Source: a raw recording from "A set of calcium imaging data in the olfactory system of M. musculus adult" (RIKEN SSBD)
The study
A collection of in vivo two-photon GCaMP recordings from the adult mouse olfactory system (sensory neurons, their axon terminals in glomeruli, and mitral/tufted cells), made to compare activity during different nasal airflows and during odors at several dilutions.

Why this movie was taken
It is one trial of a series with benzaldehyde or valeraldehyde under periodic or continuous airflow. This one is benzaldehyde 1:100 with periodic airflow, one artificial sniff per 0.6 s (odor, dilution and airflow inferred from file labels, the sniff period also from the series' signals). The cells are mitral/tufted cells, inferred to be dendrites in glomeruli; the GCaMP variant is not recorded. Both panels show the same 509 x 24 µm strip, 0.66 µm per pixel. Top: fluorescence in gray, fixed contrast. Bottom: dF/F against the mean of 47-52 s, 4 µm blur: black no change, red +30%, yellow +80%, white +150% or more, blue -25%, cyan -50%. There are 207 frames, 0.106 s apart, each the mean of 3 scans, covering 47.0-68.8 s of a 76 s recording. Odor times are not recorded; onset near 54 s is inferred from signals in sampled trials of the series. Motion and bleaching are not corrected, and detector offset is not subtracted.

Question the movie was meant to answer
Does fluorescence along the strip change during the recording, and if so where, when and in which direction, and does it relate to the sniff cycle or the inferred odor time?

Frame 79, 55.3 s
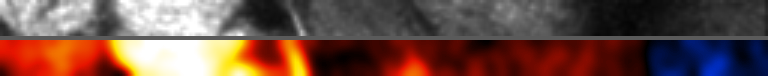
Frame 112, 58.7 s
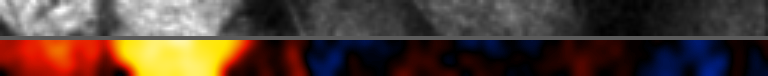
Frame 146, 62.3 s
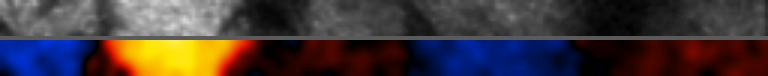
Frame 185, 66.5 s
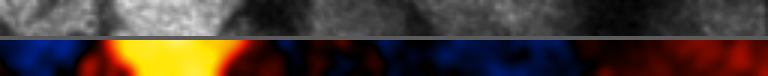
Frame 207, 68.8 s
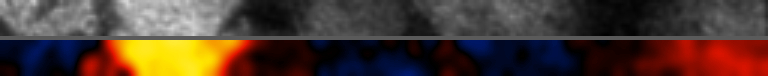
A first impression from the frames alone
Tonic calcium plateau outlasts the probable odor offset while sniff modulation nearly vanishes. Seen: the kymograph through the second glomerulus shows clear sniff stripes before and during the odor response. The stripes almost disappear near 60.5-60.7 s, while the signal stays about 70-90% above its mean to the end. Neighbours still follow the sniffs, so airflow continues. Notes: the remaining swing is 3-4% either way, against about 12% before odor, and valeraldehyde trials leave no such plateau. Established: glutamate input to mitral/tufted cells can be tonic or decay slowly after odor (PMC8059884). Inference: residual benzaldehyde in the mucus may hold these sensory neurons in a steady state that hides or adapts their airflow response. Persistent firing within the glomerulus, or compression by the indicator, could also flatten the rhythm.

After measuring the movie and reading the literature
Glomerulus stays on after odor; airflow rhythm reverses
In one strip of mouse olfactory bulb, one glomerulus stayed bright for at least 8 seconds after all four benzaldehyde pulses, and in both trials with artificial sniffs its response to each sniff of clean air shrank to about a quarter and came nearly half a cycle out of step.

The tests that would identify the cause, namely sensory axon recordings, an odor trace and silencing, could not be run. What follows is what these movies show in one strip, apparently one mouse.

Before odor, glomeruli follow artificial sniffs of clean air. Benzaldehyde strongly excites two neighbours, G1 and G2. When odor ends, G1 falls below baseline, while G2 keeps 93-101% of its late-odor response to the end of the movie, in 4 of 4 benzaldehyde movies, two of them under continuous airflow. The plateau is absent in 2 of 2 valeraldehyde movies, but that odor drives G2 weakly, so odor identity and strength are not separated. Odor end near 60.5 s is inferred from the last odor-locked pulses under continuous airflow, at 60.2-60.7 s.

In both periodic benzaldehyde trials the sniff rhythm in G2 falls to 0.24 of baseline. What remains is nearly inverted, by -2.91 and -2.87 rad; two halves of baseline differ by 0.12 rad at most, and all six subregions agree. G1 shows the same in 2 of 2, with no plateau. In valeraldehyde G2 keeps 78% and its phase. So the reader's observation stands, but the plateau is not needed to remove the rhythm.

Not everything fits. G4, excited by benzaldehyde, does not reverse (-0.71, -1.21 rad) and its rhythm grows; with valeraldehyde it shifts by about 2.45 rad without much loss. Other excited glomeruli keep their phase. I therefore withdraw any general rule.

Could processing have made this? Averaging three scans still leaves over five frames per sniff and acts equally before and after. Clipping is negligible. Sniff-locked movement would give about 0.05 gray units, against 3 observed. Compression can shrink a rhythm but not invert it. Bleed-through remains a partial rival: subtracting half of G3 lowers the G2 shift to -2.32 and -1.98 rad, and G1 to -1.65 in one trial. The amplitude loss survives every subtraction. Gray and dF/F panels disagree on plateau size, not its presence.

Inference: retained benzaldehyde or a metabolite may keep sensory neurons active (about 50%), or mitral/tufted cells may discharge persistently (about 35%). Adapted sensory input might weaken airflow excitation and expose sniff-timed inhibition; untested.

Persistent mitral discharge is known (review PMC7485133), and tonic or slowly decaying glutamate signals too (PMC8059884). Left as possibly new is the reduced, near-inverted clean-air rhythm in G1 and G2. The source paper, whose Fig. 8/S8 may show it, was not available.

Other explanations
INDICATOR COMPRESSION as sole cause, about 4%. For: a worst-case Hill curve cuts gain to 0.19, so it could account for the amplitude loss. Against: at overlapping fluorescence odor rhythm SD is 0.172 versus 0.055 after; monotonic compression does not invert phase; G1 changes while dim.

BLEED-THROUGH or out-of-focus light shaping the residual rhythm, about 20%. For: G3 lies within about 1 rad of the residual; subtracting half of G3, an extreme fraction, lowers the G2 shift to -2.32/-1.98 and the G1 shift to -2.50/-1.65 rad; the dark gap also brightens in odor. Against: subtracting 10% of G3 leaves G2 at -2.95/-2.82, subtracting adjacent gaps leaves -3.07/-2.99, and the amplitude loss remains (0.17-0.43) in every case.

MOTION, under 2%. Against: sniff-locked movement is at most 0.16 display px, which with the G2 gradient of 0.31 per px gives about 0.05 gray units against 3.1-3.3 observed (a 2 px control shift was recovered).

ODOR STILL DELIVERED, about 4%. Against: pulses stop at 60.2-60.7 s, other glomeruli undershoot or rebound then.

SLOW INDICATOR DECAY, about 2%. Against: G2 flat while G1 falls.

SNIFF-LOCKED DILUTION of retained odor could reverse G2, but not naturally undershooting G1.

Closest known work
Nearest, PMC7485133 (opened, passages): review stating mitral cells show persistent discharge after odor stimulation, citing Matsumoto et al. 2009 (not opened). Same: activity outlasts odor. Left as new: airflow rhythm reduced and near-inverted afterwards, also in a glomerulus without a plateau.

PMC8059884 (opened, passages): glutamate onto mitral/tufted dendrites can be tonic without respiratory coupling, and some increases return slowly after odor. Differs: glutamate; no comparison of clean-air rhythm before and after odor in the passages read.

PMC13066794 (opened, passages): mitral/tufted glomerular imaging, post-odor responses anticorrelated with odor responses. Matches the G1/G4 undershoot; G2 has the opposite sign.

PMC6597857 (opened, passages): mitral excitation outlasting sensory input, often over 4 s. Differs: single odor inhalations.

PMC9352350 (opened, passages): a very sensitive benzaldehyde glomerulus (8E-11 M), making trace odor plausible; no matching offset result in passages.

PMC4585128 (abstract only): habituation reflects reduced peripheral input. Differs: tested with odor.

PMC3761593: not in the open collection.

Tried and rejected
A general link between strong odor excitation and phase reversal, proposed in my first draft: rejected, because G4 with benzaldehyde and other excited glomeruli do not reverse.

The reader's idea that the plateau hides the airflow rhythm: unnecessary, since G1 changes without it.

Saturation as sole cause: a Hill model alone could not exclude it; phase and G1 argue against it.

Motion: measured and too small. The first unbounded registration failed in the main movie by jumping to a false match, so it was replaced by a bounded one with a control.

Carry-over of the plateau into the next trial: not comparable across movie contrasts.

Pulsed residual odor: no detectable G2 rhythm after offset under continuous airflow (0.002-0.009 against errors of 0.005-0.006).

